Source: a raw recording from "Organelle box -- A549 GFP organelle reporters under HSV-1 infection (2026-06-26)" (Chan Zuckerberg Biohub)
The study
Live A549 human lung adenocarcinoma cells, each well carrying one GFP-tagged organelle marker, were left uninfected or given mCherry-tagged herpes simplex virus 1 (HSV-1) at MOI 3 and imaged on a spinning-disk confocal.

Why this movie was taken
It is one of 32 infected fields (wells B2 and C2) for the H2BC21 marker, with 9 uninfected fields (well A2) for comparison; it is from well B2 and was not chosen for what it shows. Four panels show one field. Top left: GFP-tagged H2BC21, a marker for chromatin (maximum projection, which may not span the cells' whole depth). Top right: label-free phase, one plane. Bottom left: the virus's mCherry, which reports infected cells, one plane. Bottom right: Hoechst (DNA), one plane. There are only 7 frames, at 0, 3, 6, 9, 12, 15 and 18 h after virus was added; cells can move, divide or detach unseen between them. Scale 0.352 µm per pixel. Contrast is fixed, gamma 0.7; the brightest parts can saturate. Bleaching, drift and focus are uncorrected.

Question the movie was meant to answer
Do the chromatin marker, DNA stain, cell shape and viral mCherry signal change over 18 h after HSV-1 is added, and if so, when and in which cells?

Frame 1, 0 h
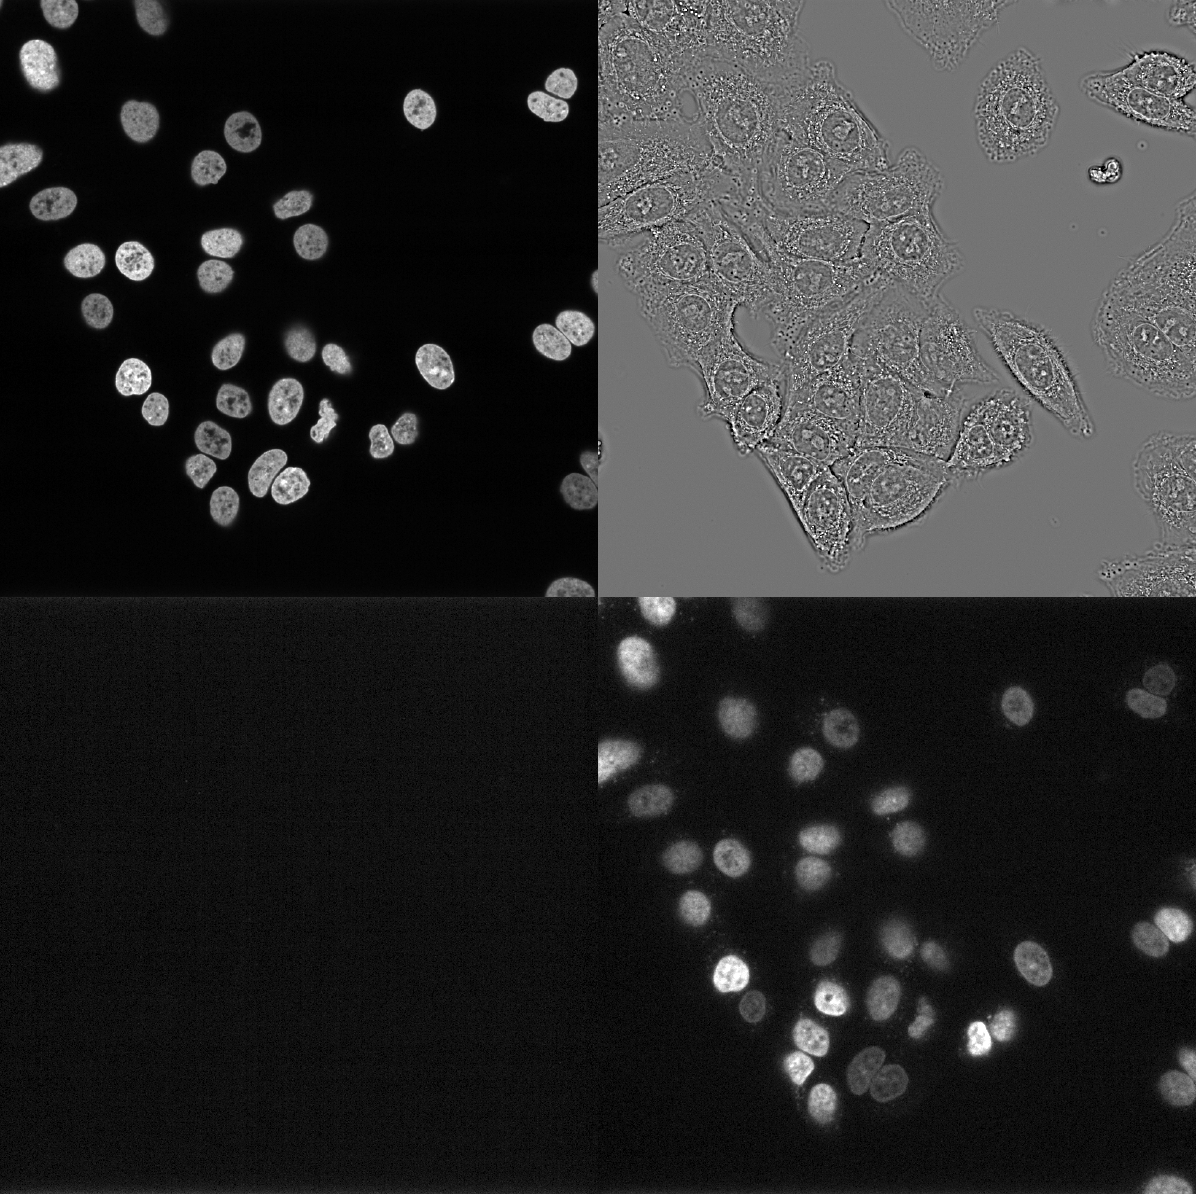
These A549 cells form an ordinary spread epithelial culture and show no sign of viral gene expression, so this frame is the baseline. They are lung epithelial tumour cells, most of them spread flat in a cohesive island with a few loners nearby. H2BC21 is a core histone built into nucleosomes, so its GFP tag outlines packaged chromatin: smooth oval nuclei with fine texture, brighter compact clumps and dark holes that match the nucleoli seen in phase. One nucleus low in the island is lobed and crumpled, an abnormality that precedes any likely viral effect. No clear mitotic figure is present, although the uninfected well shows that this line is dividing. Hoechst labels the same nuclei but does not scale with H2B; two adjacent large nuclei at the island's lower edge carry strong H2B but weak Hoechst, perhaps reflecting dye uptake or efflux as well as focal plane.

HSV-1 is known to deliver its DNA through nuclear pores, transcribe it with host polymerase II and build replication compartments that push host chromatin toward the nuclear rim. At MOI 3, about 95% of cells should receive at least one infectious unit if delivery is random. The mCherry panel is blank, as expected before reporter synthesis; it cannot show which cells have bound virus. The experiment asks when each cell lights up and whether its chromatin and shape change with it.

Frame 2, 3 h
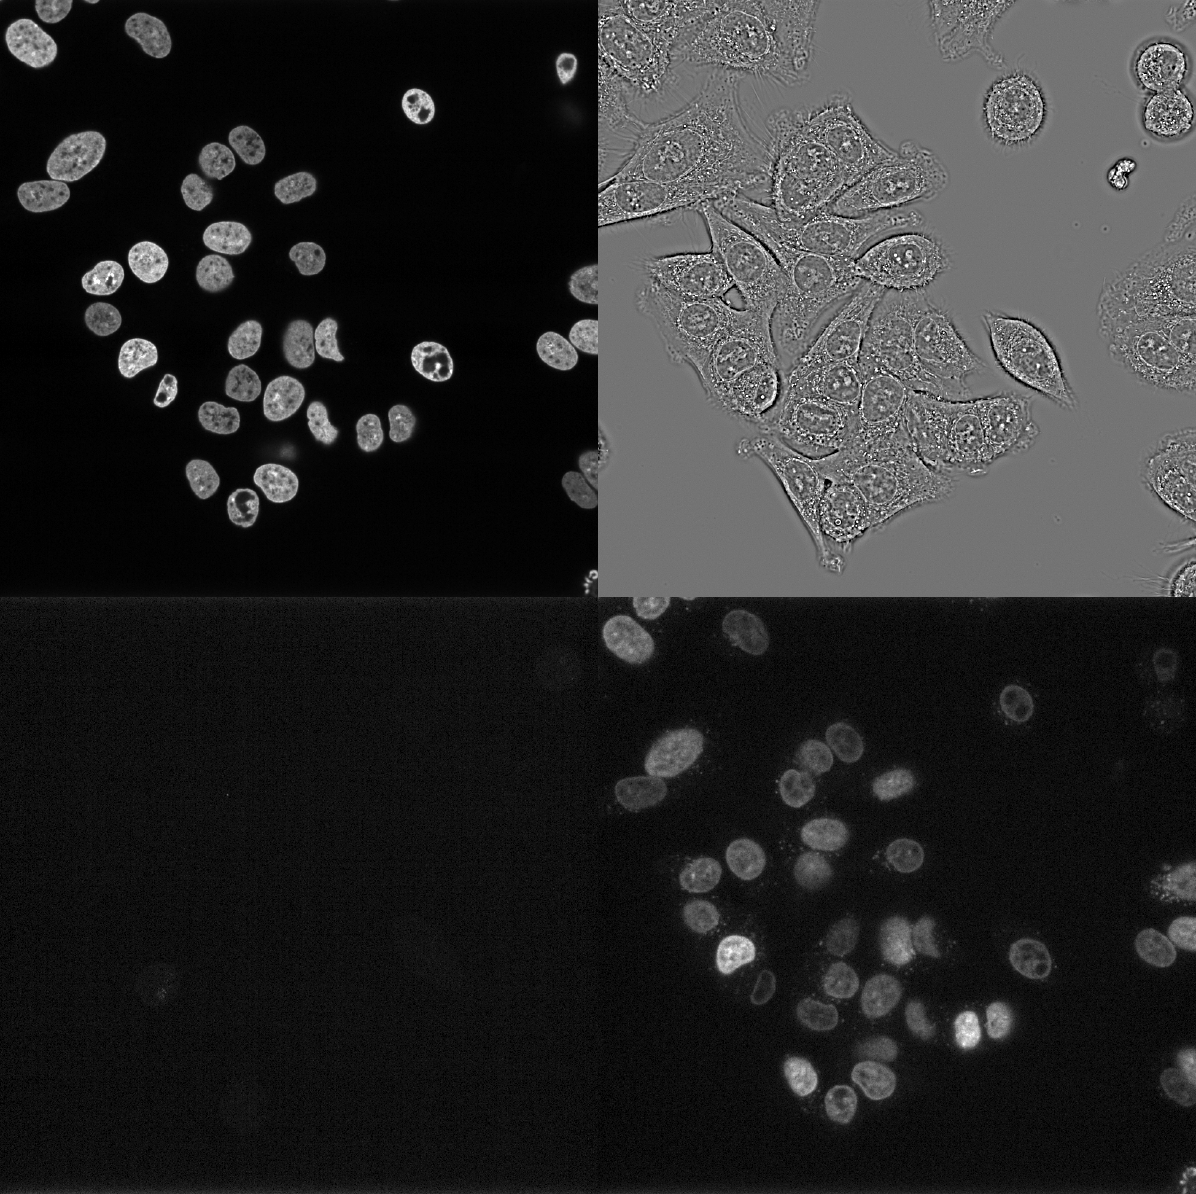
HSV-1 gene expression has begun in a minority of cells, and their chromatin is already being rearranged. Very faint mCherry now marks four cells: the spindle-shaped loner, two at the island's lower and left edges, and one of the rounded pair outside it. Their nuclei match: H2B, evenly textured at 0 h, now surrounds large smooth voids with a bright rim, and Hoechst is also hollow in several. The isolated cell has the same voids while its mCherry is not clearly above background, so chromatin change can come before detectable reporter. Early viral replication compartments probably fill these voids; in Vero cells small compartments coalesce and host chromatin moves outward at about 4 h (PMC6832731). Merged or enlarged nucleoli could contribute because neither is labelled.

The isolated cell and the neighbouring pair have rounded up, probably as adhesion and cytoskeleton change. Visible nuclei there are hollow, without condensed chromosomes, which argues against mitosis. The spindle-shaped loner remains spread, so chromatin remodelling can precede rounding.

Most island cells remain spread with ordinary chromatin and no detectable mCherry; they may be infected but slower. The crumpled nucleus is smoother, so its earlier shape was not fixed.

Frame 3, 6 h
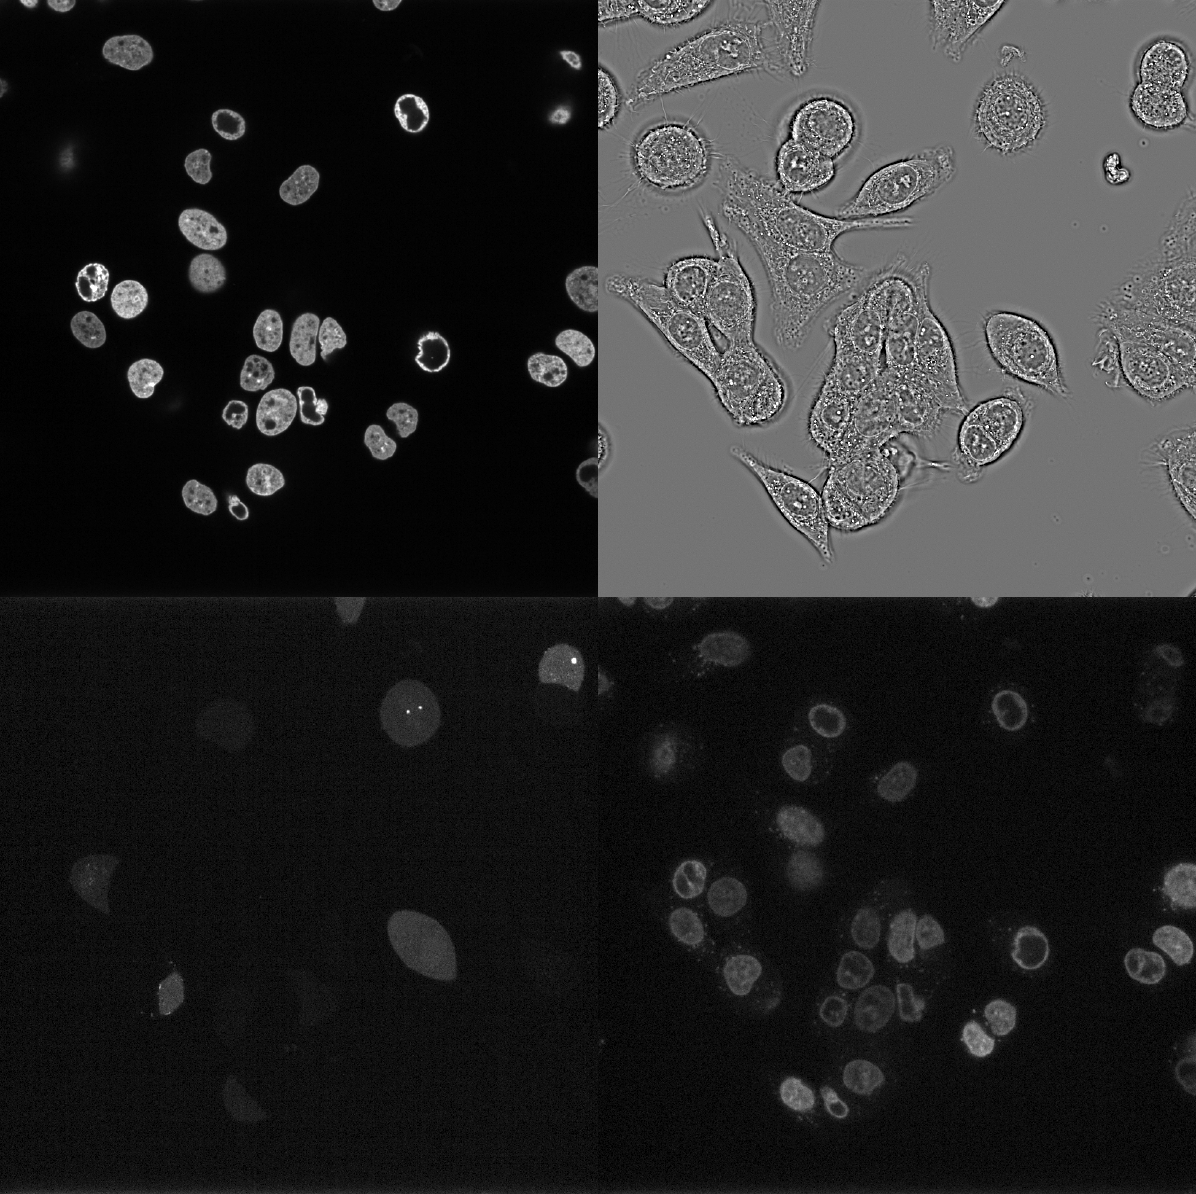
Viral gene expression is now accelerating in the early-infected cells, and displacement of their chromatin is nearly complete. The spindle-shaped loner, barely above background at 3 h, is filled with mCherry; its H2B has gone from a patchwork around several voids to a thin, bright rim around one cavity, with Hoechst following. A void that takes up most of the nucleus is too large for merged nucleoli, strengthening the case for coalesced replication compartments. This cell is still spread, so chromatin loss from the interior does not require rounding.

More cells are joining: the nucleus at the island's left edge, the formerly crumpled one and a few others are newly hollow, mostly with faint mCherry. At the lower edge, one hollow nucleus has shrunk and deformed.

The island is splitting as contacts fail or cells migrate. Some cells have rounded without detectable mCherry, including one whose blurred chromatin leaves mitosis possible. Many nuclei keep ordinary texture, showing asynchronous progress. Bright mCherry puncta in two rounded cells may be protein aggregates or viral assemblies.

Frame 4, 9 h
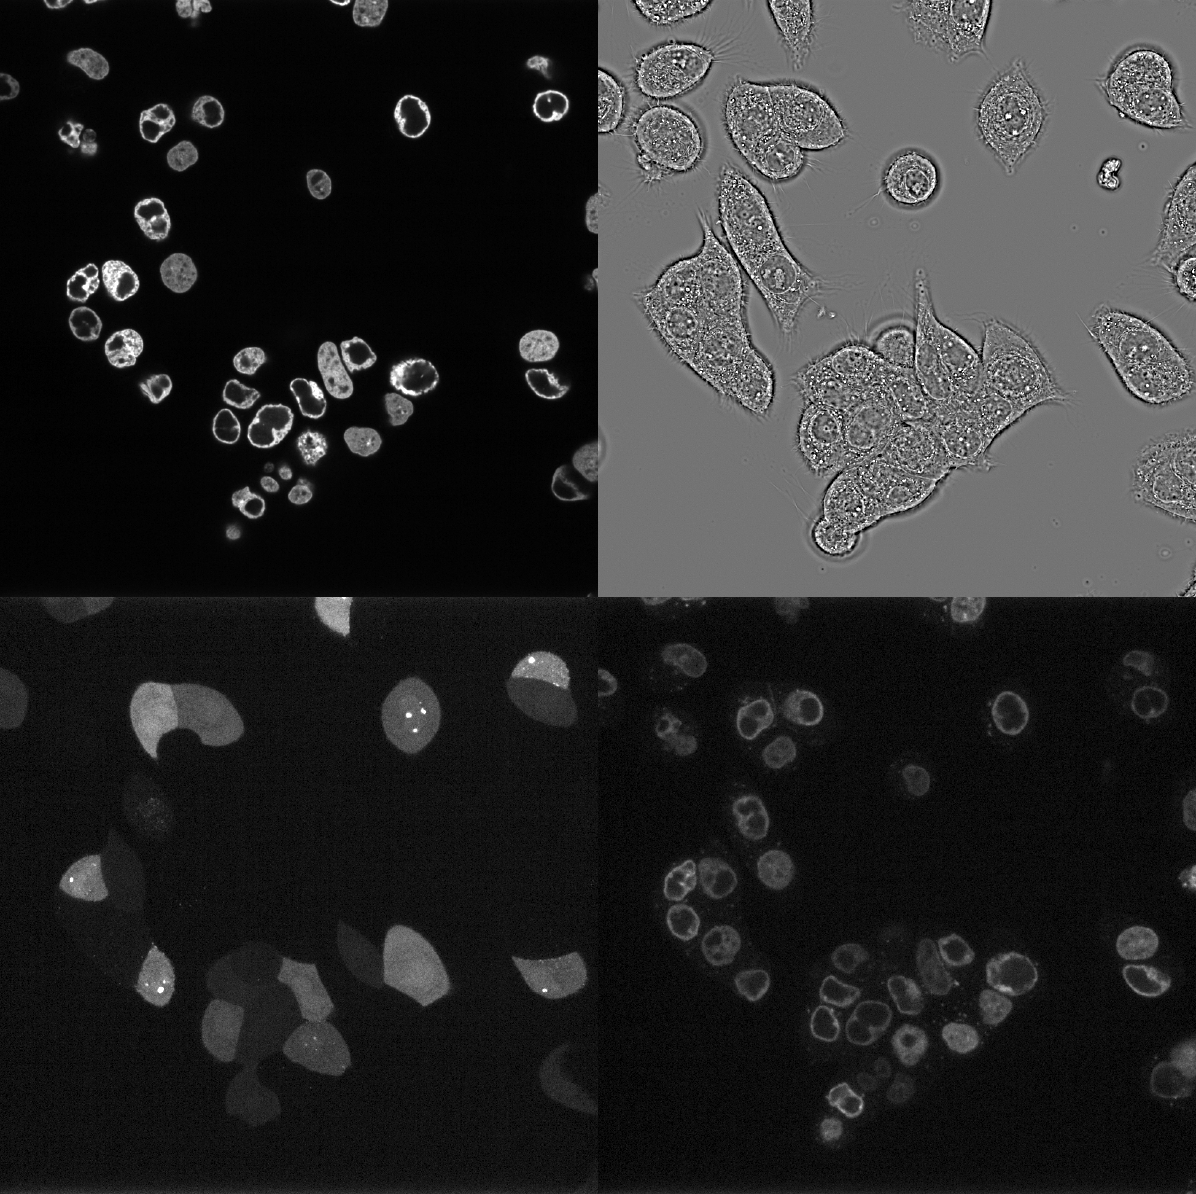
Infection has moved from a minority to most of the field: about two-thirds of the nuclei that could be scored now sit in mCherry-positive cells, and a similar share are hollow. Slower primary infections may be entering their replicative phase, or progeny may be starting new ones; in fibroblasts, waves of new expression at 8 and 11 h were put down to secondary infection (PMC6570482), and this movie cannot tell the two apart. The large central island nucleus, textured at 6 h, now has two broad cavities bounded by thin H2B and Hoechst rims. Chromatin displacement can therefore nearly finish within three hours, even though this cell's mCherry is still weak. Left-hand neighbours also have hollow nuclei with little mCherry, and a newly rounded isolated cell already has voids in its H2B with no detectable mCherry, so reporter brightness is a poor measure of nuclear stage.

The first isolated cell, round since 3 h, has drawn out into a spindle despite its hollow nucleus and more numerous mCherry puncta, so its rounding was partly reversible and not a terminal loss of adhesion. The spindle-shaped loner and other lower cells now pack against the central island, but the left-hand group and the upper cells stay separate: the original sheet has broken into compact clusters and not re-formed.

Several small H2B bodies at the island's lower edge, and unequal lobes in the upper-left cell that was round and blurred at 6 h, could be fragmented nuclei or products of faulty division; the gap hides which.

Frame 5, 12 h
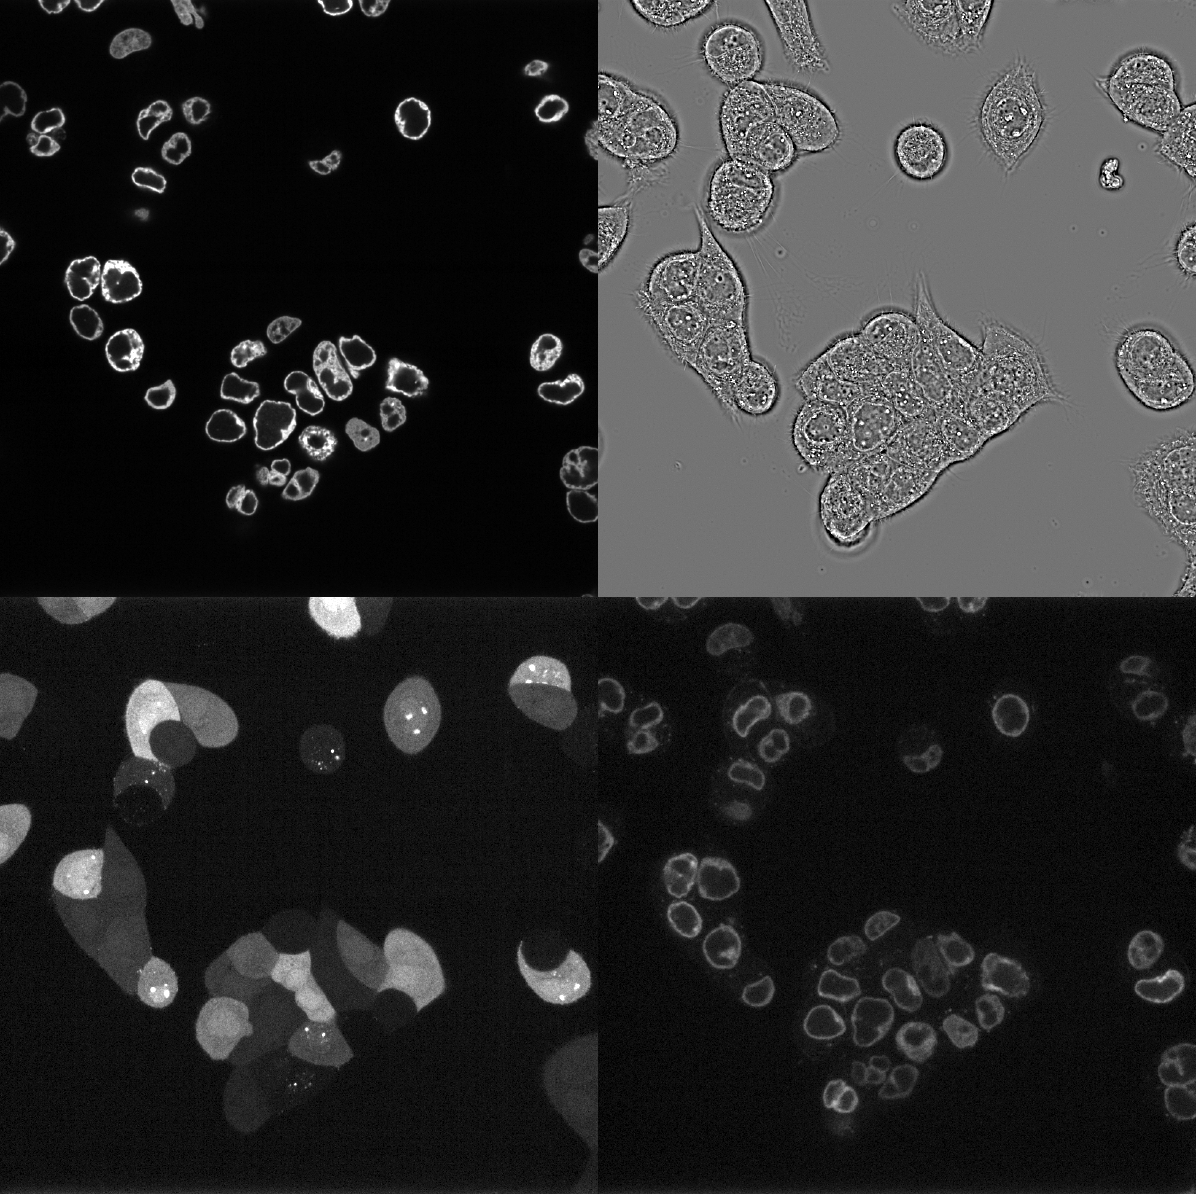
Infection is now closing in on the slow cells, while nuclei that started earlier complete their remodelling. The isolated round cell, which had H2B voids but no detectable mCherry at 9 h, now has a distorted, patchy nucleus and faint mCherry with puncta, so in this cell rounding and chromatin change were both visible before the reporter. The upper-left cell that had several lobes at 9 h now holds two clean H2B rims with mCherry barely above background, another case of a lagging reporter. In the pair at the right, by contrast, the previously ordinary nucleus has developed voids as its cell gains faint mCherry beside its bright partner, so the two changes can also appear in the same interval.

In the large central island nucleus, the two cavities have merged into one, as expected if replication compartments coalesce. Its mCherry remains weak, whereas several neighbours have brightened markedly, perhaps because of differences in viral gene dose or protein synthesis.

Some small lower-edge H2B bodies now have rims around voids rather than solid chromatin, which favours micronuclei or lobes over apoptotic fragments. The kidney-shaped nucleus at the upper left stays textured and mCherry-negative although its cell has rounded, so rounding alone does not identify infection.

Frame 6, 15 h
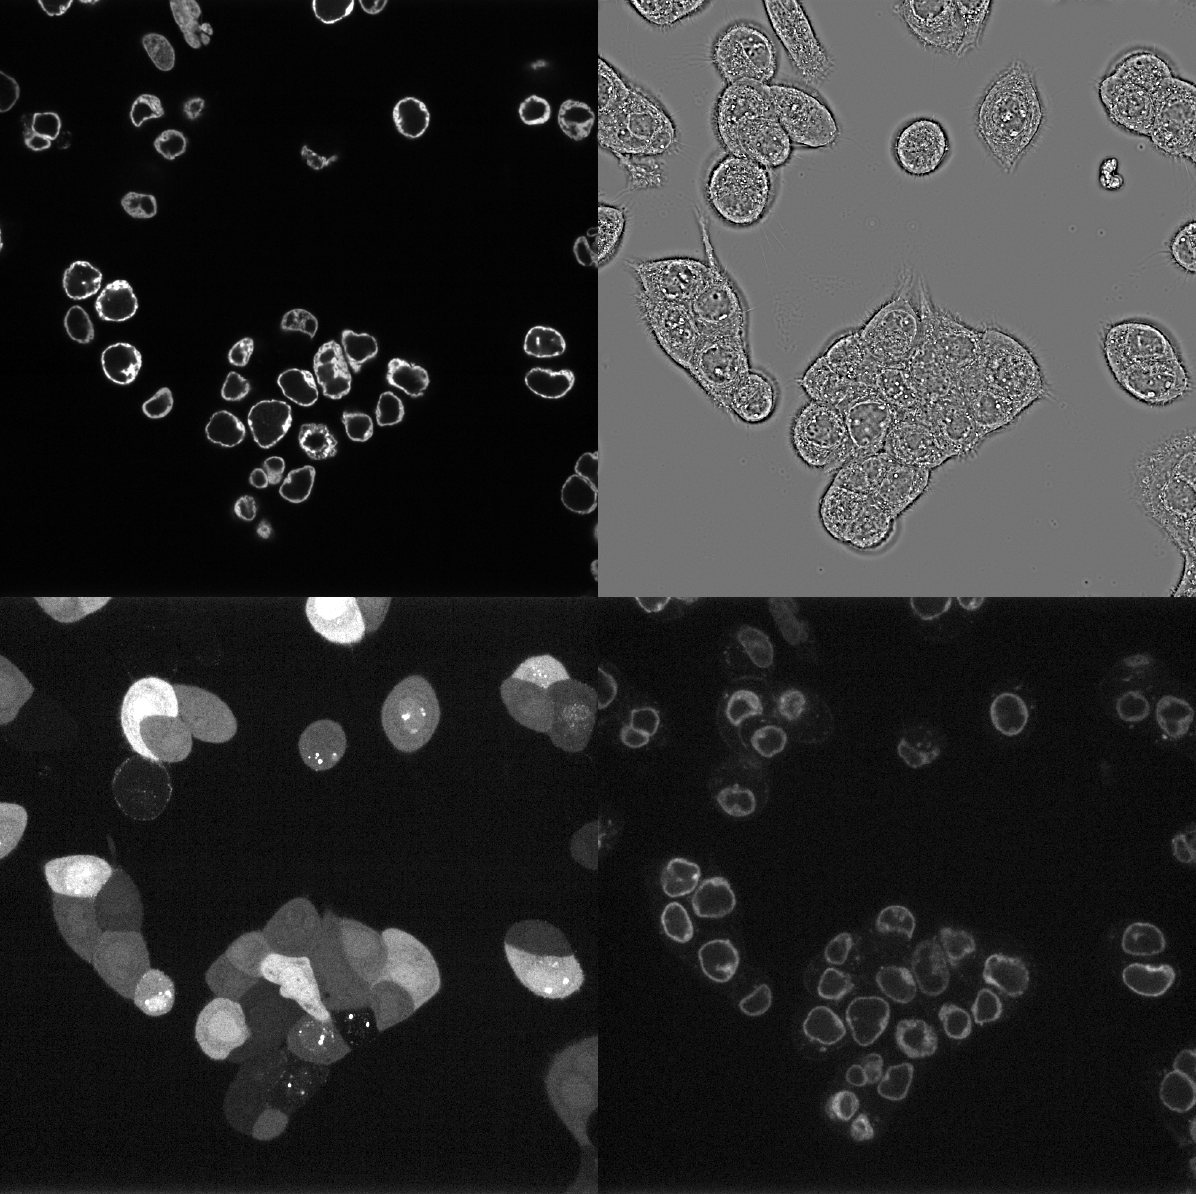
Infection is now converting most of the remaining slow cells, and reporter expression is catching up with chromatin change. In the right-hand pair, the nucleus that was developing voids at 12 h now has a thin H2B rim, and its cell's faint mCherry has strengthened. The two-nucleus cell at the upper left, hollow with almost no reporter at 12 h, has gained weak diffuse mCherry, which supports the reading that nuclear remodelling can precede clearly detectable reporter. At the island's top, a nucleus that was still largely textured has opened partial voids as its cell's faint mCherry brightened. A lower-right neighbour went from textured to a clean rim within this single interval, with mCherry puncta over at most weak diffuse signal, so strong reporter is not required for this chromatin state.

The isolated round cell has brightened while its nucleus stays collapsed and irregular. Below the upper-left cluster, two partly overlapping cells now appear as one, with one visible nucleus and mCherry puncta along its edge. Its diffuse mCherry is much weaker than the infected partner had at 12 h, so the slower partner has probably stayed and the other detached or moved, though fusion is possible.

The kidney-shaped nucleus remains textured and its cell mCherry-negative, so it is uninfected, restrictive or very slow. Most infected cells remain attached, without widespread lysis.

